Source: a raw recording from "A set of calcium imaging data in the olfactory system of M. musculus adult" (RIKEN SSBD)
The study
In vivo two-photon GCaMP imaging of sensory neuron cell bodies, their axon terminals in olfactory bulb glomeruli, and mitral/tufted cells, comparing activity during nasal airflow (natural breathing, artificial sniffing or continuous flow) and during odors.

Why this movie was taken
It is one trial of a series on mechanosensory (airflow) responses, not chosen for what it shows. It films olfactory sensory neuron cell bodies in the epithelium; GCaMP (variant not recorded) brightens when calcium rises. Site and odor stimulus are inferred from a folder name; odor identity is unknown. Artificial sniffing is inferred at one cycle per 0.6 s. Stimulus times are not recorded; odor onset near 49 s is inferred from sampled trials of the series. Both panels show the same 509 x 24 µm strip (0.66 µm per pixel). Top: fluorescence, lightly smoothed. Bottom: dF/F against the 42-47 s mean, 3 µm blur, detector offset not subtracted: black no change, red/yellow/white increases (+18/+48/+90% or more), blue/cyan decreases (-15/-30%). 282 frames, 0.106 s apart, each the mean of 3 scans, cover 30.0-59.8 s of a 60 s recording. Airflow may move tissue; motion and bleaching are uncorrected.

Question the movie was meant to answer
Does fluorescence in these cell bodies change during artificial sniffing and around the inferred odor time, and if so when and in which cells?

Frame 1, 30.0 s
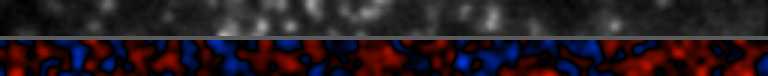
Olfactory sensory neurons in the nasal epithelium are at rest or only weakly active here, with no cell standing out as responding. Each mature neuron extends a dendrite to the mucus, where its cilia typically carry one type of odorant receptor, and an axon to the olfactory bulb. From other work, receptor activation drives Golf and adenylyl cyclase 3, cAMP opens cation channels, and calcium-gated chloride efflux adds to the depolarization. Calcium in the soma, reported by GCaMP, probably rises mainly through voltage-gated channels during firing. Some of these neurons also respond to airflow pressure through the same cAMP cascade, so a sniff can excite them without added odor. The trial asks which cells follow artificial sniffing (about 0.6 s per cycle) and which respond to the odor inferred near 49 s.

Scattered somata stand out from dimmer neighbours, most densely left of the strip's centre; this could reflect GCaMP expression, resting calcium or focal depth, so brightness alone does not identify active cells. Relative to the later 42-47 s baseline, weak increases and decreases form a patchwork that does not follow the somata, as expected from noise in dim tissue. Slightly more positive patches toward the right end could be slow calcium differences, bleaching or tissue shift; one frame cannot show sniff-locking.

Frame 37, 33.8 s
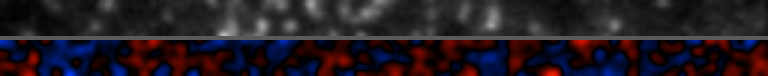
The sensory neurons hold a steady average calcium level while their tissue follows a fast rhythm with a 0.60 s period, matching the inferred artificial sniff. Over about six cycles GCaMP fluorescence in dim tissue swings by roughly ±2-3%, and by ±5-8% at several somata, while averages over whole cycles show no responding cell. The elongated soma right of centre and the bright cells at the left edge of the bright group swing in the opposite phase: they dim as the rest brightens. Their dips below the 42-47 s level therefore belong mostly to the sniff rhythm, not to a slow calcium difference.

Airflow-sensitive neurons could in principle produce such a rhythm; axon terminals of these neurons do lock to sniffs (PMC7378796). But the somata here are either in step with tissue that contains few bright cells or almost exactly opposite to it, with no measurable intermediate lag, and lateral shifts are well under 0.1 µm. That fits tissue moving slightly through the focal plane with each sniff, since axial movement brightens some structures as it dims others (PMC7318612). A small calcium component beneath this cannot be excluded.

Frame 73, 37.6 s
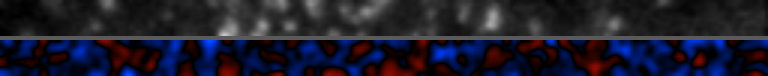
The sensory neurons remain at a steady calcium level, with no soma showing a GCaMP rise or fall that outlasts a sniff cycle, while the 0.6 s rhythm continues through another six or so cycles. The swing stays near ±2% in dim tissue and ±4-6% at the most affected somata. The elongated soma right of centre still brightens when its surroundings dim, and its average over whole cycles stays within about 2% of the 42-47 s level, so it has gained no calcium. The flips between weak increases and decreases toward the right end are this rhythm as well as noise; no progressive bleaching is evident.

Unchanged phases from cycle to cycle suggest mechanical movement driven by the airflow more than a neuronal response, which would be expected to adapt or to vary in lag between cells. Stability does not mean that these cells are silent. If airflow held some neurons at a steady, partly adapted calcium level both now and during 42-47 s, that baseline would cancel it.

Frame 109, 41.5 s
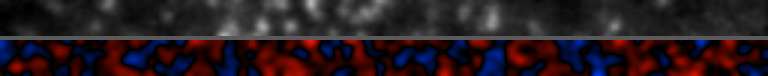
The sensory neurons do not change their calcium level as a group here; fluorescence keeps rising and falling across the field with each 0.6 s sniff. Averaged over whole cycles, the dim tissue stays within about 0.5% of the 42-47 s level from 37.6 to 41.5 s, and no soma becomes a responder. Moments taken slightly more than one cycle apart can make this rhythm look like a slow rise from about 38 to 41 s, but every cycle contains both the increase and the decrease.

The elongated bright soma right of centre continues to move oppositely, dipping by about 5% as its surroundings brighten. Calcium entering many neurons at each sniff would not readily make one bright soma lose signal in exact antiphase; a small shift in depth, carrying that soma out of focus as other tissue comes in, explains both. Airflow is thus visibly moving the epithelium, or driving it in some other strictly paced way, without a detectable sustained neuronal response.

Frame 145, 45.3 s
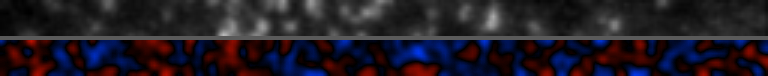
The sensory neurons stay at a steady calcium level through about six more sniff cycles. Dim tissue swings by about ±2% every 0.6 s, and the elongated soma right of centre and the left edge of the bright group keep the opposite phase, at about ±4-5%. Averages over whole cycles stay within about 0.3% of baseline in non-responding tissue. The slightly positive moments at 44.0-44.6 s and the near-zero one at 45.3 s are different points in this cycle plus noise. The dark patch right of the main cell group at 45.3 s lasts a single moment, so it is not a neuron losing calcium.

This interval lies within 42-47 s, so averages near zero are partly built in, but the rhythm is not: subtracting a fixed mean cannot remove it. The pre-odor epithelium is therefore being paced by airflow, most likely through small movement in depth, while any calcium response to each sniff is too small to separate from that movement.

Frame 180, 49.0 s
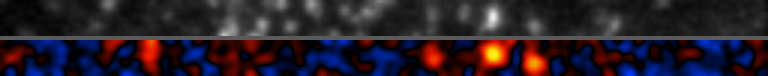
A few olfactory sensory neurons abruptly gain calcium between 48.7 and 49.0 s, the first clear response in this trial. The elongated soma right of centre and a site far to the left, where no soma had stood out, begin first, near 48.7-48.8 s; the dimmer soma to the right of the elongated one follows within about 0.1 s and a dim site just right of centre by 49.0 s. GCaMP brightens most in the elongated soma, to roughly +50% by 49.0 s. Many bright neurons, including the group left of centre, barely change, so resting brightness did not predict responsiveness. The elongated soma shows no gain from 47.2 s once its sniff rhythm is averaged out.

This sparse pattern at the inferred odor time fits odor binding to receptors carried by only some neurons, with cAMP-driven firing probably admitting calcium to their somata. The rises far exceed the ±2-6% movement-like rhythm, and the same cells begin at the same time in three repeat trials, so tissue movement cannot explain them. A pressure change as odor flow switches on could also recruit airflow-sensitive neurons, and these data do not exclude that. The small onset differences may reflect odor access, receptor sensitivity or firing threshold.

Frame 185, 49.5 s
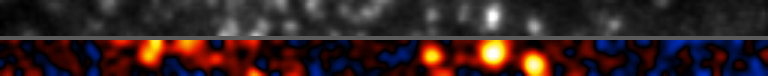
The responding sensory neurons keep gaining calcium for another half second, and more sites join them. GCaMP in the elongated soma climbs to the display limit near +90% by 49.5 s, and the dimmer soma to its right reaches about +80% at its centre. The sites just right of centre and far to the left reach roughly +50%. Another dim site, about 24 µm from the far-left one and thus two or three cell widths away, begins near 49.2 s. Weaker rises also start at the edges of the bright group left of centre from about 49.2-49.4 s, most clearly at its lower edge, while most of its bright somata do not respond.

Continued climbing over most of one sniff suggests that calcium entry still outpaces removal, although slow GCaMP binding would also prolong the rise. The later sites may have less sensitive receptors, receive odor later, or simply have taken longer to exceed noise. Unsubtracted detector offset probably understates rises in dim cells. The brief field-wide gain at 49.2 s is a crest of the sniff rhythm; the elongated soma pauses in its climb at that moment, in keeping with its opposite phase, so this is not recruitment. Odor and airflow onset remain inseparable.

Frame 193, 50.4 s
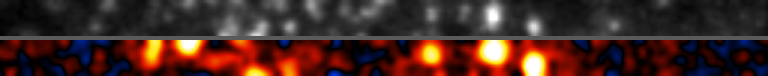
The odor-time response now diverges between cells: the first far-left site nearly levels off while the others are still gaining calcium. Averaged over the sniff rhythm, that site holds near +45%, so calcium entry and removal are probably close to balance there. The site just right of centre has not levelled; it rises from about +50% to above +60%. The site beside the far-left one overtakes its neighbour and reaches about +90% at its centre by 49.9 s, and the soma right of the elongated one reaches the display limit, which hides any further change in the strongest cells. The elongated profile brightens mainly in its upper half, about 4 µm from its resting centre, so it probably contains two overlapping cells of which one responds.

In the bright group left of centre, a site at the lower edge strengthens to about +35%, centred about 5 µm from the bright soma there and so perhaps a separate, dimmer cell. A neighbouring soma begins to rise near 49.7 s. Odor accumulation across sniffs, or differing receptor sensitivity, could produce this staggered recruitment.

Sniff-paced dips interrupt the rise, most plainly beside the far-left site. They coincide with dips in non-responding tissue, so movement probably contributes and pulsed calcium entry cannot be read from them.

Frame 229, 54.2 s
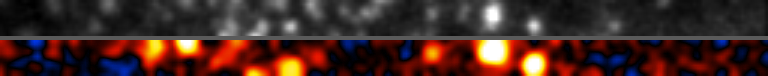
The sensory neurons remain active for more than five seconds after the rise began, but their time courses now separate. Averaged over sniff cycles, calcium at the site just right of centre peaks near +70% at about 51.4 s and falls steadily to about +48% by 54 s. The site at the upper edge of the bright group peaks near +32% around 52 s and eases to +26%, and the lower-edge site slips from about +44% to +39%. The soma beside it, uncertain earlier, is now a clear responder, climbing from about +22% to +44%; its uneven course, with crests near +60%, is the sniff rhythm riding on a smooth rise. The elongated soma stays at the display limit, with at least a 2.5-fold rise in its responding half near 52-53 s.

Opposite trends within one small field argue against bleaching or a simultaneous loss of drive in all cells. Declining cells may be adapting, probably through calcium-calmodulin reducing cAMP-channel sensitivity (PMC7198493), or firing less through depolarization block, while pumps and exchangers clear somatic calcium. The late climber may see weaker or slower odor drive.

The rhythm has grown beyond proportion at the far-left pair, in step with surrounding tissue, but at the site right of centre in the opposite phase. Opposite phases fit newly bright cells moving through focus better than calcium pulses at every sniff. Odor offset is unknown.

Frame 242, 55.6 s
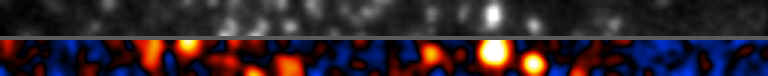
Most responding sensory neurons lose a little calcium, although none returns to rest more than six seconds after onset. The soma right of the elongated one shrinks from a saturated GCaMP signal at 54.2 s to a small peak near the display limit by 55.6 s. Averaged over sniff cycles, the first far-left responder eases from about +46% to +41% and its neighbour from above +70% to about +64%; the site just right of centre falls from about +47% to below +40%, and the lower-edge site from about +38% to +31%. The elongated soma's saturated area also contracts by about a quarter, so it too is probably declining. The late climber instead stays on a plateau near +45%.

Adaptation or waning odor could let calcium removal outpace entry in most cells, while entry and removal stay balanced in the climber. Its drops at 54.4 and 55.6 s are troughs of the 0.6 s sniff rhythm, which here swings it by roughly ±10% and non-responding tissue by about ±2% in the same phase. The rhythm is therefore locked to airflow, but its sharing with non-responding tissue points to movement more than to calcium falling and re-entering within each sniff.

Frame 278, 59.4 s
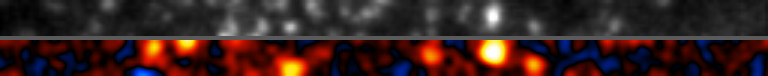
The responding sensory neurons lose calcium at different rates, and none is fully switched off some ten seconds after onset. Averaged over sniff cycles, the soma right of the elongated one declines fastest, from above +80% to roughly +45% at its centre by 59 s. The far-left pair falls from about +41% to +30% and from +64% to +50%, the site just right of centre from +38% to +27%, and the lower-edge site of the bright group from +31% to +17%. The elongated soma remains saturated at its core, but the saturated area shrinks by more than half, so it is losing calcium as well.

The late climber is the exception: it holds a plateau near +45% until about 57 s and then eases only to about +41%. Its peaks and troughs from about +30% to above +50% are the 0.6 s sniff rhythm, not renewed calcium gain.

Clearance probably exceeds entry in most cells, through adaptation or waning drive, while the climber still receives effective input, is less adapted, or clears calcium more slowly. The dip shared with non-responding tissue at 57.5 s is one more sniff trough. The rhythm is thus regular throughout, although its movement-like phases leave odor and airflow contributions to calcium unseparated.

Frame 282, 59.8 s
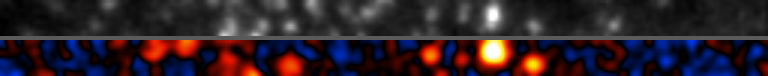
The recording ends with the sparse response still present nearly 11 s after onset, and this last half second adds no new neuronal event. The late climber drops from a peak near +50% to about +30% by 59.8 s, and the far-left pair weakens at the same time, as non-responding tissue swings from +2% to -1.5%: the trough of one sniff cycle. Such a fast, shared fall reflects the movement-like rhythm rather than calcium clearance by pumps, and the climber's cycle average just before it is still about +40%. The elongated soma stays near the display limit, its right-hand neighbour is near +40-45%, and the site just right of centre remains around +25-30%.

Over the trial, a few sensory neurons gained calcium abruptly near the inferred odor time, with staggered recruitment and mostly slow, unequal decline. Receptor-specific odor drive with adaptation fits best, but an airflow contribution cannot be excluded. A 0.6 s rhythm ran through the tissue before and during the response; its in-step or opposite phases suggest small movement in depth, so fluorescence was sniff-locked, whereas sniff-locked calcium was not demonstrated in any cell.

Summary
Olfactory sensory neurons convert odor, and in some cells airflow pressure, into cAMP (PMC7198493). From other work, cAMP opens cation channels and the resulting firing admits calcium to the soma, where GCaMP reports it. From 30 s to about 48.6 s the neurons held a steady average calcium level, while fluorescence across the tissue swung by about ±2%, and by ±4-8% at several somata, with a 0.60 s period matching the artificial sniff. Between 48.7 and 49.0 s a few cells gained calcium abruptly: the elongated soma right of centre and a site far to the left first, then the soma to the right of the elongated one and a dim site just right of centre. A second far-left site joined near 49.2 s. Weaker sites at the edges of the bright group followed from about 49.2-49.4 s and a slower soma there from 49.7 s, which climbed to a plateau near +45% by 54-57 s. Most responders declined from about 51-52 s onward at different rates, probably through adaptation or waning drive, with calcium clearance outpacing entry. At the end the elongated soma was still near the display limit, its right-hand neighbour near +40-45%, and several others above rest.

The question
For the odor time, the answer is clear: somatic fluorescence rises in a sparse set of cells from 48.7 s, is strong at 49.5 s and persists at 59.8 s. The same set responds at nearly the same times in three companion trials, so movement or chance cannot explain the main rises. Attribution to odor remains inferential, because onset time is inferred, every companion trial has the same design, and a switch in airflow could coincide with the odor.

For artificial sniffing, fluorescence does change: a 0.6 s rhythm runs through the field before and during the response and recurs in all four trials. It is strongest at certain somata, including the late climber and, in the opposite phase, the elongated soma. Because dim tissue shares it and phases are almost only in step or opposite, with no consistent lag, slight movement in depth is the likeliest source. No cell showed a sniff-locked signal that must be calcium. Sniffing was already under way when the clip began, so a response to its onset, or a sustained one, cannot be judged.

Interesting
1. Resting brightness did not predict responsiveness: dim sites responded while many bright neurons did not, and even the elongated profile brightened mainly in its upper half, as if only one of two overlapping cells responded. Receptor identity, rather than resting calcium or GCaMP level, may decide recruitment. The pattern repeats across four trials, so I am sure of it, less of the cause. An odor panel with a calcium-insensitive co-label would test it.

2. Neurons in one field, about 95 µm apart, followed different courses: the site just right of centre fell from about 51.4 s while the late climber was still rising until about 54 s. The climber is also the slowest in the companion trials. Receptor sensitivity, odor access or calcium-calmodulin adaptation could differ between cells. The divergence is secure after averaging over sniff cycles; the mechanism is not. Several concentrations, and neurons carrying calmodulin-insensitive channels, would separate these.

3. After the odor, the sniff rhythm grew beyond proportion in the far-left pair, in step with the tissue, and also at the site right of centre, in the opposite phase. Odor pulses at each sniff could modulate calcium, but opposite phases fit newly bright cells moving through focus better. Confidence is moderate. A calcium-insensitive co-label or fast volume imaging, with odor-free sniffing and pauses in airflow, would separate movement from sniff-locked calcium. The two far-left sites lie about 24 µm apart and start about 0.3-0.5 s apart, so they are probably two cells.

